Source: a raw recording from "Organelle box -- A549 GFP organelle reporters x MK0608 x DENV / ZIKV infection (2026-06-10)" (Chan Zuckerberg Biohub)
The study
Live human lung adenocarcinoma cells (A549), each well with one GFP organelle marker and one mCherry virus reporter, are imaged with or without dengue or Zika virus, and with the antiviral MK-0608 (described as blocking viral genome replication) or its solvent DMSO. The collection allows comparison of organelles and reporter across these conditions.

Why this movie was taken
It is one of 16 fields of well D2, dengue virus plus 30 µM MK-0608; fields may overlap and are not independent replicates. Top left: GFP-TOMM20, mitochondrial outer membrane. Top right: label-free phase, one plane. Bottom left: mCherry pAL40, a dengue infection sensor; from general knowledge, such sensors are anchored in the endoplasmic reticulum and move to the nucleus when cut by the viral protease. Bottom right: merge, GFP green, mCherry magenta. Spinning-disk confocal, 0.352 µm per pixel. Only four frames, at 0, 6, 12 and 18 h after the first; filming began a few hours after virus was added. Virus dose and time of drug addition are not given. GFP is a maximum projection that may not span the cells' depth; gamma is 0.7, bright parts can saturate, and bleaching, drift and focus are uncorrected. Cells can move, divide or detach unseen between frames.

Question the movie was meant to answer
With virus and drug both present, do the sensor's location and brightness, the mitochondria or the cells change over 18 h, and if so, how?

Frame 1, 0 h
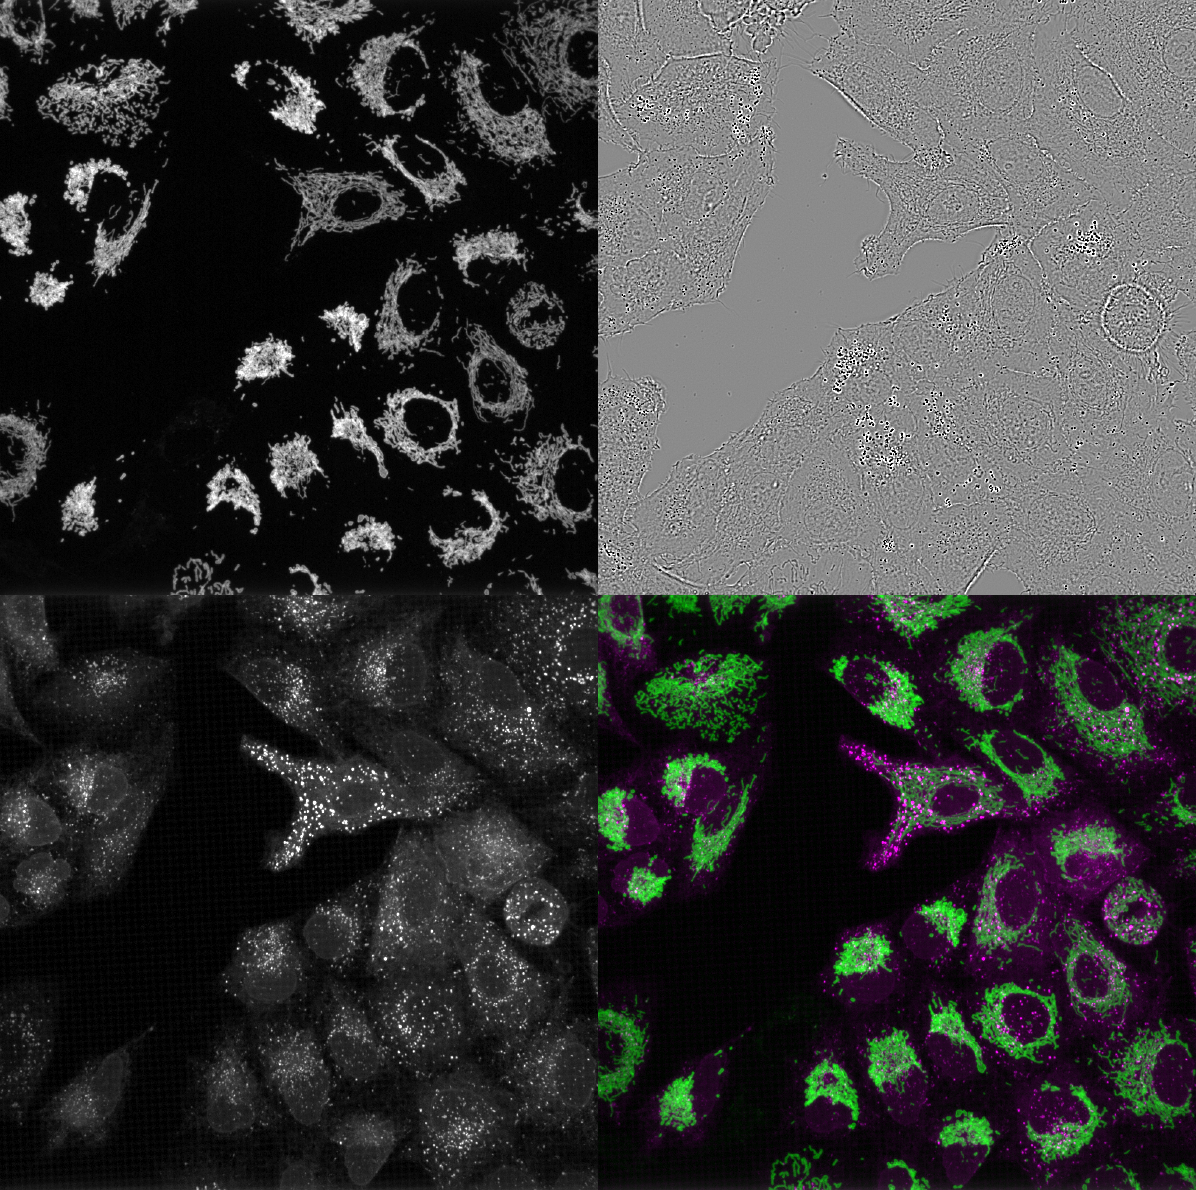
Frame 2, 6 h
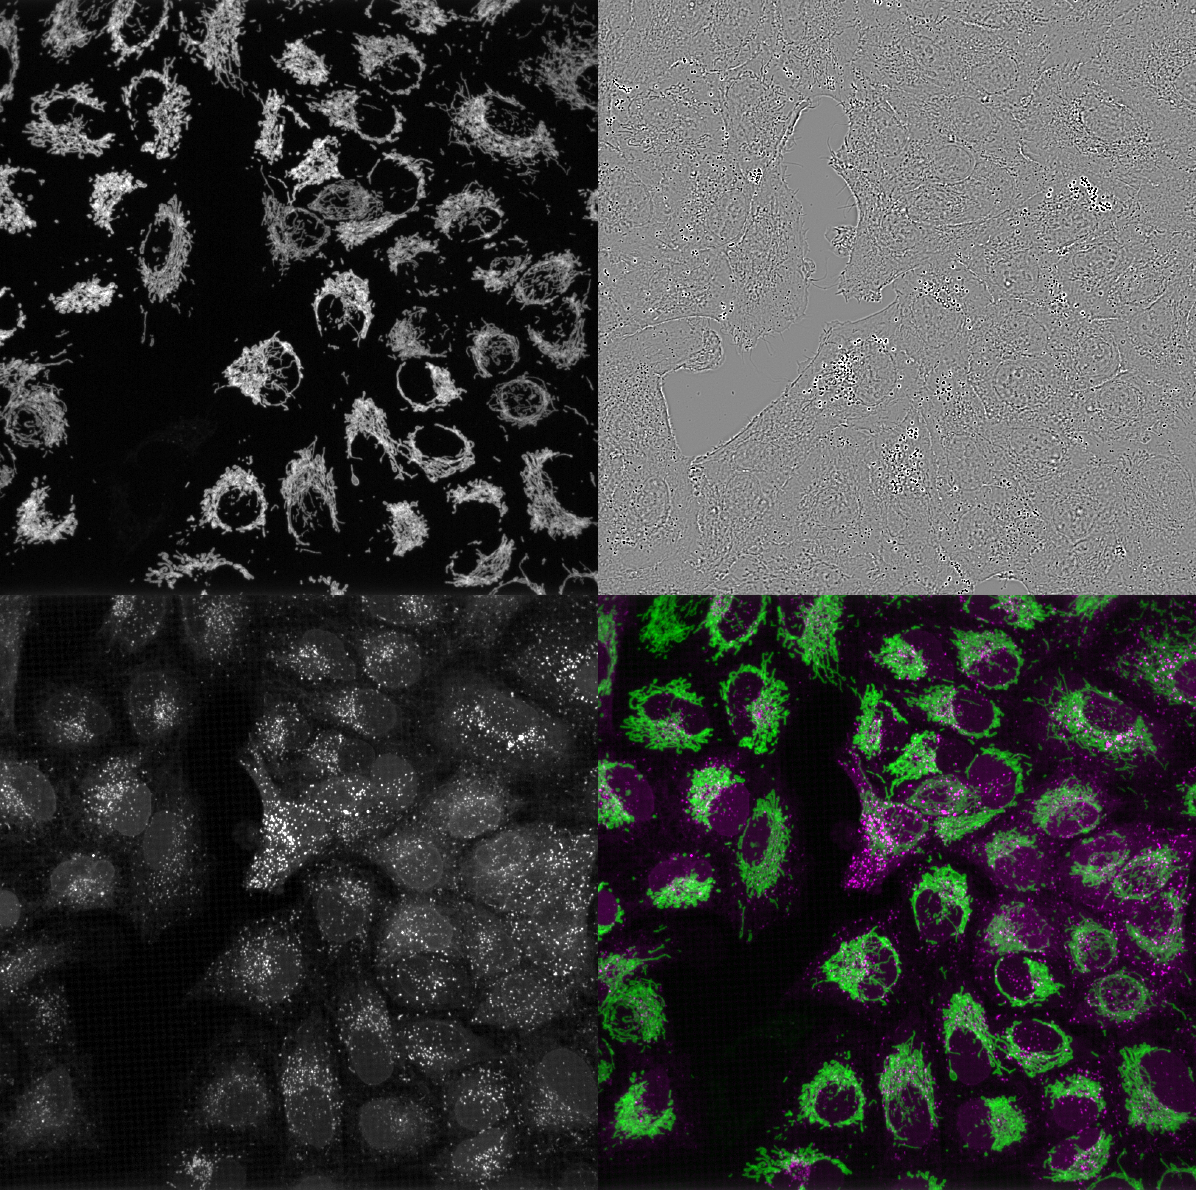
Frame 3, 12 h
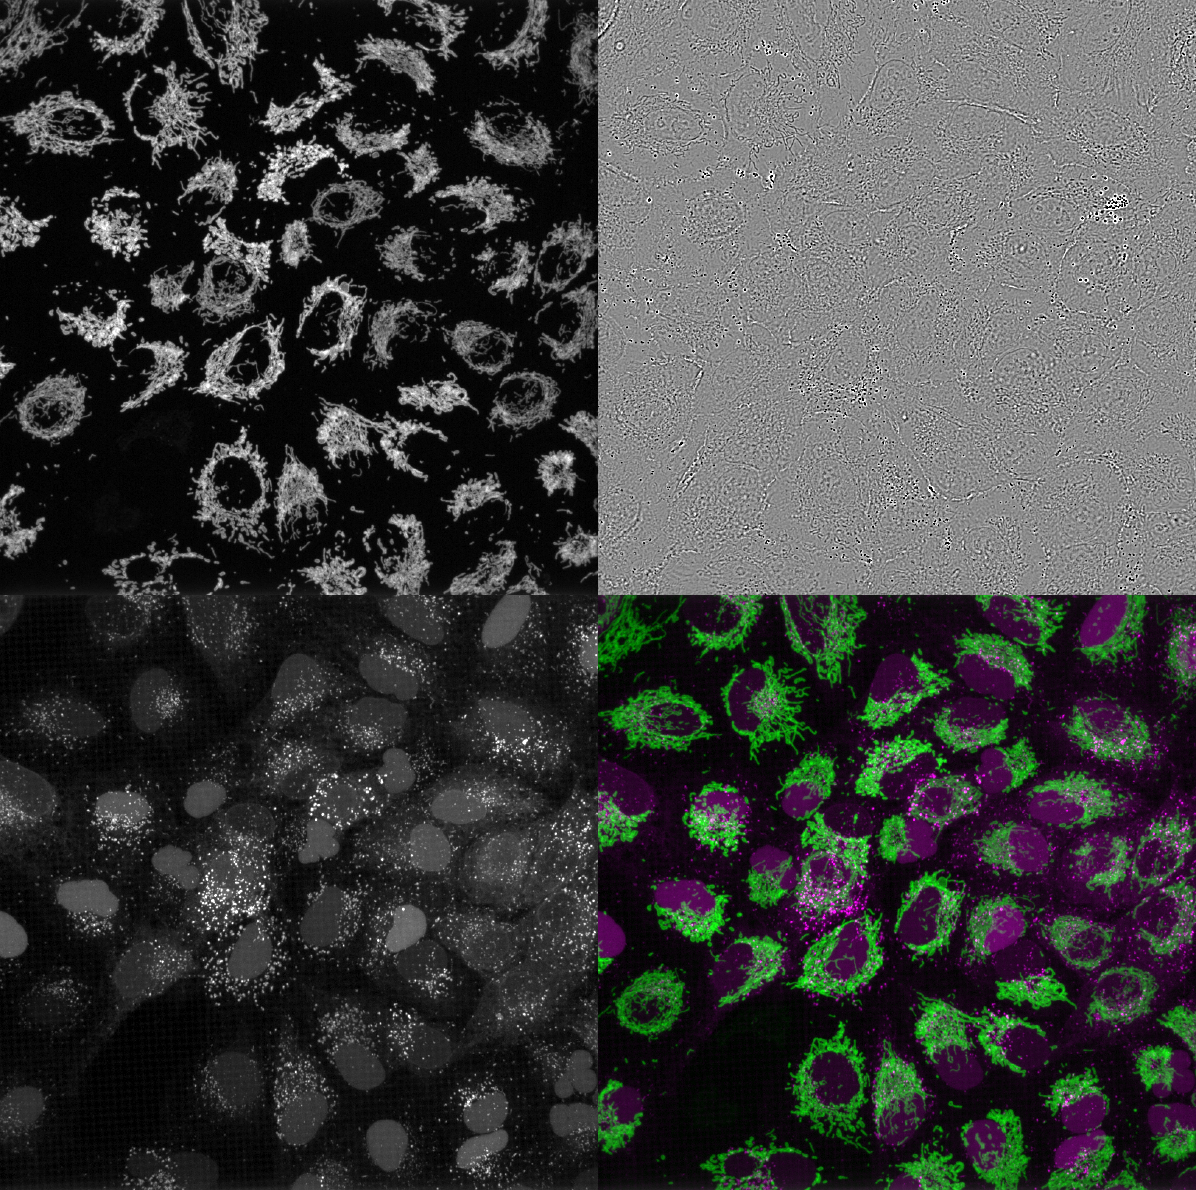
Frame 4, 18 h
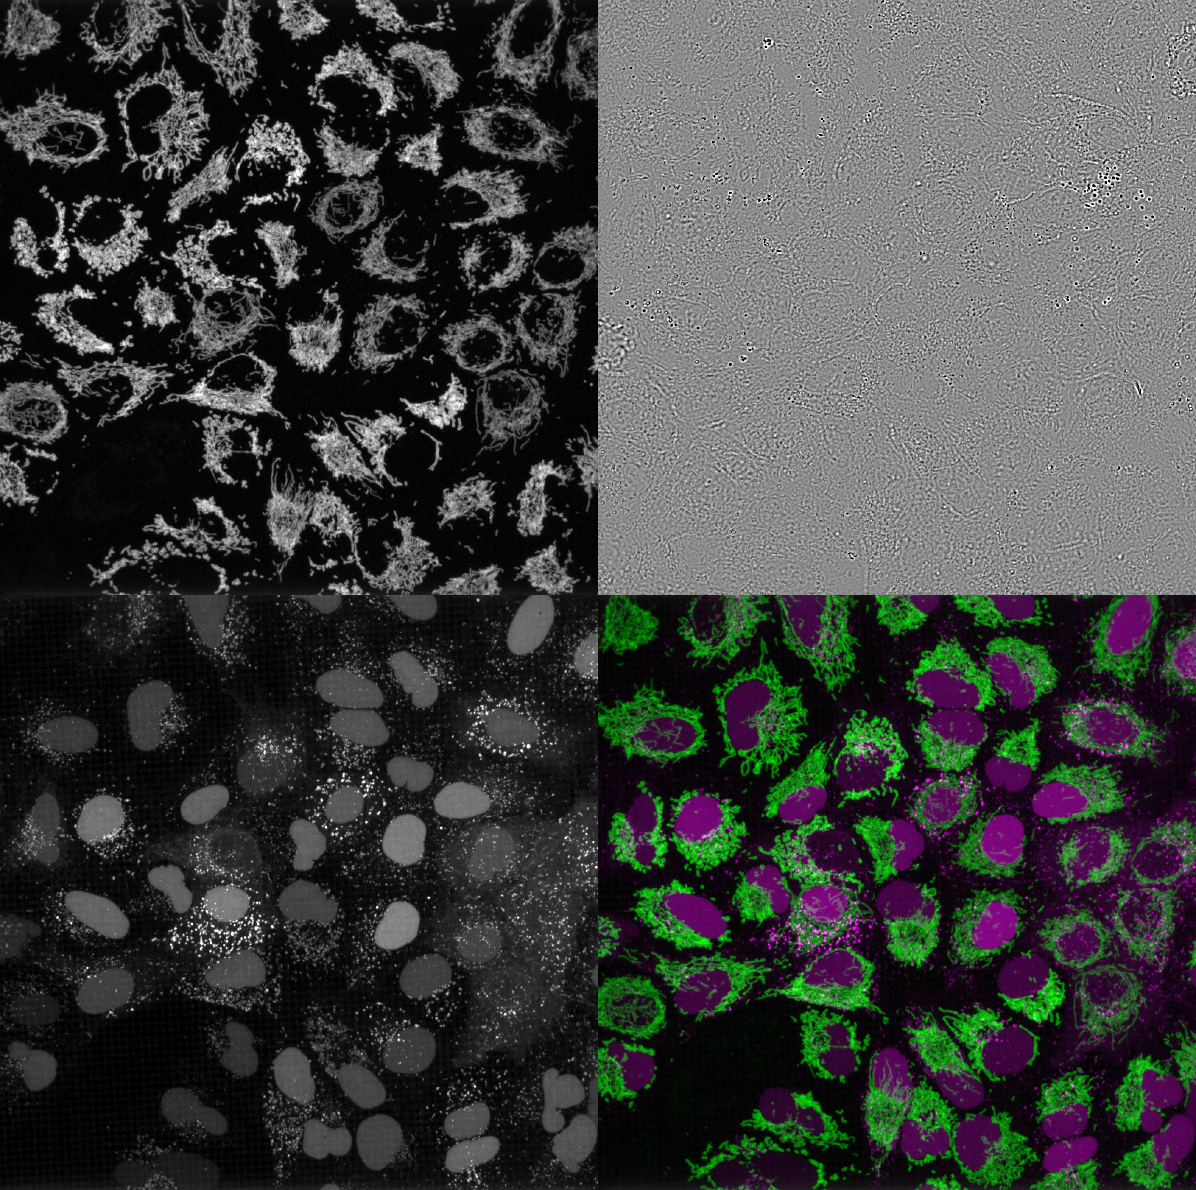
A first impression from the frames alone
The dengue sensor shifts to nuclei despite MK-0608, but late and gradually. Seen: the cells start with sensor haze and dim nuclei, show faint nuclear discs at 6 h, many filled nuclei at 12 h and most at 18 h, while the haze fades. From the earlier comparison, uninfected wells do not do this and dengue with DMSO gets there about 6 to 9 h sooner. A full block of genome copying should leave only protease made from incoming RNA. Inference: either incoming genomes make enough protease to cut most of the sensor slowly, or the drug was late or leaky. The first would mean this sensor can report infection without replication, which matters for drug screening.

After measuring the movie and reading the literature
Dengue drug postpones the sensor signal, not blocks
In one well of dengue-infected lung cells given the polymerase blocker MK-0608, the infection sensor still fills most nuclei by 18 hours (113 of 121 hand-picked nuclei in three fields), roughly 6 to 11 hours later than in the one solvent-treated field compared.

What cannot be tested here comes first: no viral RNA, dose series, drug timing, copying-dead virus or replicate well is available, so the cause of the late signal is inferred.

What is seen is clear. The sensor begins as a haze over the cell body with bright dots. In the main movie, dengue plus 30 uM MK-0608, nuclei with more than twice the cytoplasmic signal go from 1/22 to 1/28, 20/38 and 37/41 at 0, 6, 12 and 18 h. Two other fields of the same well reach 33/35 and 43/45, or 113/121 together. Automatic picks give lower fractions, 74-90%, and crowded unshifted cells may be undercounted. In 20 nuclei matched between 12 and 18 h, the nucleus brightened in 19 and the cytoplasm dimmed in 19; one went the other way.

The solvent field is shifted by 6 h, 24/27. Uninfected cells show 1/18 with drug and 3/18 with solvent at 18 h, with median ratios near 1 and no field of filled nuclei. The delay is about 6 to 11 h against one solvent field, a little wider than the first reader's 6 to 9 h.

Projection or focus could add out-of-focus haze to nuclei, and gamma changes apparent contrast, but all movies share the processing and only infected wells shift. Total signal is kept in the main movie. With frames 6 h apart, timing is interpolated.

Two readings compete. Cleavage is slow at first, then speeds up in 3 of 3 drug fields to 66-85% of the solvent field's peak. I favour copying that is reduced or postponed, about 70%: published EC50 values are 5-15 uM and late addition weakens the compound. Against this, 11 uM nearly abolished Zika antigen in Vero cells. Protease from incoming genomes alone keeps about 15%, because stable protease accumulating after a lag comes close to two of three fields. Unequal infection of the two wells keeps about 13%.

The record reports no result. The nearest paper, PMC5697845, already shows a dengue protease sensor falling with dose of a close analogue. What is left is the live course: a signal postponed, then largely completed. Practically, a single late reading would miss most of the delay. That is an expected case of partial antiviral action.

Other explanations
1. Protease from incoming genomes only, no copying: about 15%. For: stable protease made steadily after a translation lag also gives accelerating cleavage; modelled interval ratios 1:2.5:4 to 1:3.8:6.7 are close to D2_2 (about 1:3:5) and D2_0 (about 1:4.5:7). Against: D2_15 has no measurable loss for 6 h and then a steep rise, and the final rate comes near the DMSO field's. Neither is decisive.
2. Different virus dose, infection time or imaging start between wells C2 and D2, with little drug effect: about 13%. For: one well per arm and one DMSO field opened. Against: both start unshifted at 0 h (C2_5 0/18, D2_15 1/22, D2_2 0/18), which is weak evidence.
3. Drug or culture effect without virus: under 1%. Uninfected + drug 1/18 at 18 h.
4. Imaging or display artefact: under 1%. Opposite changes in nucleus and cytoplasm of the same cells in 19/20 at fixed contrast.

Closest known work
Nearest: PMC5697845 (passages read). Dengue NS3-protease sensor cells with a Cre-based nuclear readout, infected with dengue and given 2'-C-methyladenosine, a close analogue, at 2.5-20 uM: dose-dependent fall in sensor signal at 24 h, in line with virus yield. Same: protease sensor, dengue, nucleoside class, partial response. Differs: endpoint enzyme readout in hamster cells, no single cells, no kinetics. Left as new: only the live time course, a shift postponed and then largely completed under drug.
PMC9640912 (passages read): ER-anchored sensor in live dengue-infected U2OS cells; nuclear signal from about 8 h, half-maximum about 14 h, none in mock. No antiviral arm in the passages read.
PMC4862633 (passages read): this compound against Zika, dose response and time of addition; bulk assays, Vero cells.
PMC7157815 (abstract; one passage): replication-defective yellow fever reporter that measures translation of incoming genomes by luciferase.

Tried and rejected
Automatic nucleus picking from TOMM20 gaps: seeds fall between cells in unshifted frames (a check overlay), so nuclei were recounted by hand; both sets are reported. Acceleration alone as proof of copying: rejected, a lagged linear model comes close in two of three fields. 'Near-normal final speed' was narrowed to 66-85% of the DMSO peak. Bleaching, saturation and display scaling: rejected. Four-frame single-cell tracking was not attempted; 12-18 h pairs only. Mitochondria were not analysed. Two searches for live protease-sensor kinetics under a polymerase inhibitor found none in openly licensed papers.

